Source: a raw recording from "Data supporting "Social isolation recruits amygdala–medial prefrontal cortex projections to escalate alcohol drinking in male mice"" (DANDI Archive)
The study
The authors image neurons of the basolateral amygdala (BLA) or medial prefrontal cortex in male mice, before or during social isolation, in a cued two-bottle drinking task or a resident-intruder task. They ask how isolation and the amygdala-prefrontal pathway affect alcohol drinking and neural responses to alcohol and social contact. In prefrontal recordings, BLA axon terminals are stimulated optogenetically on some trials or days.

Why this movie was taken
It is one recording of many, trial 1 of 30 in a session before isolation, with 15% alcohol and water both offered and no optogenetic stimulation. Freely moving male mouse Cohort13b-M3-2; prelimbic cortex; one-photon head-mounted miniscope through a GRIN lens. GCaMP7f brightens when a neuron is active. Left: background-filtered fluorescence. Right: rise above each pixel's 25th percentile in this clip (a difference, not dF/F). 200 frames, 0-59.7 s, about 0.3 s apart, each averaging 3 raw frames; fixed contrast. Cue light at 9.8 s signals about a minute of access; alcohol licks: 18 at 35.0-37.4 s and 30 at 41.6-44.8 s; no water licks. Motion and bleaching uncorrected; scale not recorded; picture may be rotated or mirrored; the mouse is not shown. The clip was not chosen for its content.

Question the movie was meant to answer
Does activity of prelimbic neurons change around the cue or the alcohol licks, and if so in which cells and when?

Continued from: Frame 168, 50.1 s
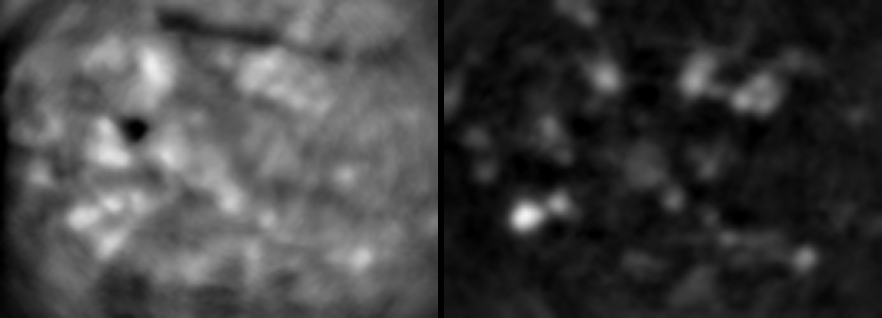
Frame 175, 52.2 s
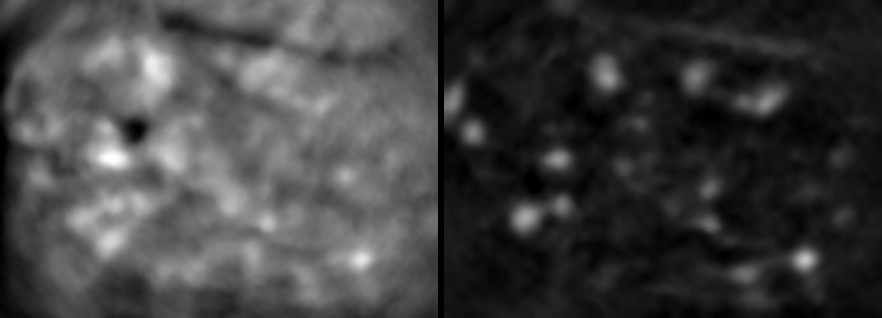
Prelimbic activity keeps turning over 5-7 s after the last lick, with no new dominant group. The cell that led below the small vessel at 50.1 s fades steadily, so its sustained spiking probably tapered soon after it overtook its neighbour. The cell between the two vessels instead climbs to a peak near 50.7-51.0 s and then declines, a course expected from a short extra burst followed by calcium clearance.

A compact cell bordering the small vessel emerges at 50.7 s and strengthens to about 51.6 s, then holds, in the filtered fluorescence too. Two cells at the field's near edge also gain signal, peaking around 51.3 and 51.6 s, while the lower-field cell stays strong. Near the long vessel, the drinking-period leader keeps dimming, but the far end of its adjoining cluster brightens to a peak at 51.0 s before it fades, so the cluster's members are driven separately.

The streak along the long vessel returns by 51.6 s, so tissue motion may contribute to the faint lower sources; the edge cells had risen strongly before it. These late, unsynchronised changes still favour ordinary turnover or unseen movement over a lick response.

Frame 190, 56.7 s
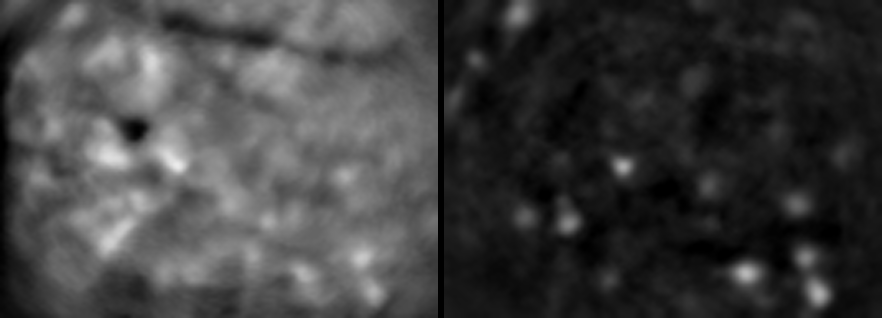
Prelimbic activity shifts to different neurons 7-12 s after the last lick, as the sources near the long vessel, including those left over from drinking, fade to little or no signal. Their decline over several seconds suggests that spiking had tapered and calcium was being cleared.

A lower-field group takes over at staggered times. Beside the strong cell there, a neighbour is distinct by 53.7 s and strengthens to about 55.8 s as the first dims; another cell close by peaks near 54.6 s and stays active. A compact cell across the small vessel brightens by 54.6 s, weakens to about 55.8 s, surges by 56.1 s and stays strong, in the filtered fluorescence too, suggesting two bursts with partial clearance between them. The cell bordering that vessel fades meanwhile.

A far-edge source emerges from 54.6 s and peaks near 55.8 s; the tissue is steady then, so real firing is likely, though the lens edge may distort its shape. With no new licks, unseen movement or ordinary turnover could explain this regrouping.

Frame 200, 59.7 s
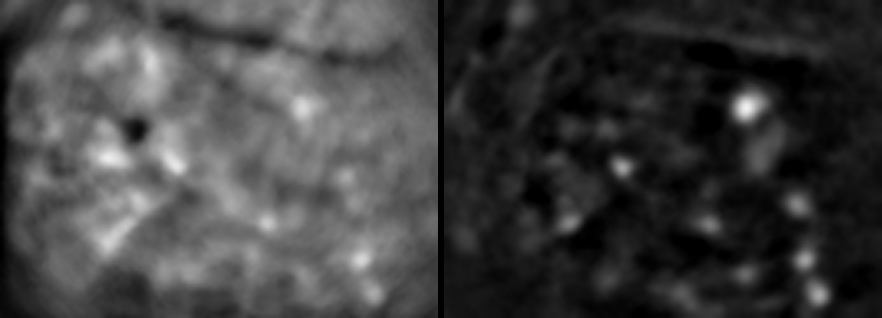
Another prelimbic neuron becomes dominant 13-15 s after the last lick, so strong recruitment does not require drinking at that moment. Near the long vessel, this cell starts by 57.9 s, is bright by 58.8 s, peaks near 59.4 s and stays high at 59.7 s, in the filtered fluorescence too, suggesting a burst followed by continued spiking or slow calcium clearance. It lies about where one member of the post-drinking cluster was active at 48.3-52 s, so it is probably a recurring cell rather than a fresh one. A far-side cell rises earlier, peaks around 58.2-58.8 s and then declines, while the strongest lower-field cells weaken. A broad source below the new leader grows by 59.7 s, probably deeper cells or neuropil.

Tissue motion from 57.3 s produces streaks, so the dip and recovery of another lower-field cell is uncertain.

Across the trial, different neurons accompany the cue and each alcohol bout, and strong transients also occur outside them, although the largest belongs to the second bout's leader. Ongoing turnover therefore remains a possible explanation; repeated trials are needed to show consistent cue or lick responses.

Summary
Prelimbic neurons fire in sparse, shifting groups. Spiking admits calcium, GCaMP7f brightens, and the signal then falls over a few seconds, so each spot is a smoothed record of recent firing. Before the cue (0-9.6 s), a dozen or more neurons are already active and trade places. After the 9.8 s cue, a mid-field neuron that had also burst at 7.8 s rises from about 11 s and peaks near 12.6 s, but no sustained group response follows. Turnover continues, and the same cells recur: one mid-to-lower neuron bursts at 21.6, 24.3, 28.8 and 30.6 s. The active group is at its largest around the first lick (34.5-35.4 s). A source beside the small vessel dominates the first alcohol bout (peak near 36.0 s), and the field is at its quietest by 40.5 s. A different neuron, near the long vessel, starts before the second bout and leads it; it and a cell below the small vessel peak during drinking or as it ends, then decline slowly. Activity shifts to adjacent and lower-field neurons, and another cell dominates at 58.8-59.7 s. Shifting input and local inhibition probably keep each group small.

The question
The movie answers it partly. Individual neurons do change around each event: the mid-field cell after the cue (10.8-12.6 s), the source beside the small vessel in the first bout (34.8-36.0 s), and, in the second, the cell near the long vessel (40.5-45.0 s) and the cell below the small vessel (42.6-44.1 s). It does not show that the events cause these changes. New cells switch on no more often in the three seconds after the cue than in the three before. The first leader turns upward within about 0.3 s of the first lick, but a source in its place had brightened near 2 and 14 s; the second begins about a second before its bout, and a source in its place rose at 20 s. The better lick candidates are the cell below the small vessel, which has no comparable earlier transient but is silent in the first bout, and a modest source at the lower far rim, which rises just after lick onset in both bouts. Two bouts, unseen behaviour, slight tissue motion and no water licks leave alcohol, movement and chance unseparated.

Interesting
1. Neighbouring neurons can follow opposite courses, most clearly below the small vessel at 48.6-50.1 s, and alternate bursts, as a pair does at 22.8-25.5 s. This could mean separate inputs or local competition through inhibition. I am fairly sure of the separate activity, unsure of the mechanism. Motion-corrected, demixed traces and pairwise correlations across trials would test it; silencing interneurons would test inhibition.

2. One rim source brightens from about 35.4 and 41.7 s, just after licking starts in each bout, and falls after each. In rats, licking activates many medial prefrontal neurons, mostly in rostral prelimbic cortex (PMC3622888), so this could be a licking or taste cell. I am confident of the timing, unsure of the meaning: it was picked from about a hundred spots and only two bouts. The other 29 trials, with water and dry licks, would test it.

3. Two neurons peak in the second bout, at about 44.1 and 45.0 s, and still hold roughly 70-80% of their peak at 46.8 s, two seconds after the last lick. This could be persistent firing, lingering taste, swallowing or slow calcium clearance. I am moderately sure that some firing continues, since most cells here fall faster. Spike inference, water-lick and dry-lick controls, and jaw-muscle recording could separate these.

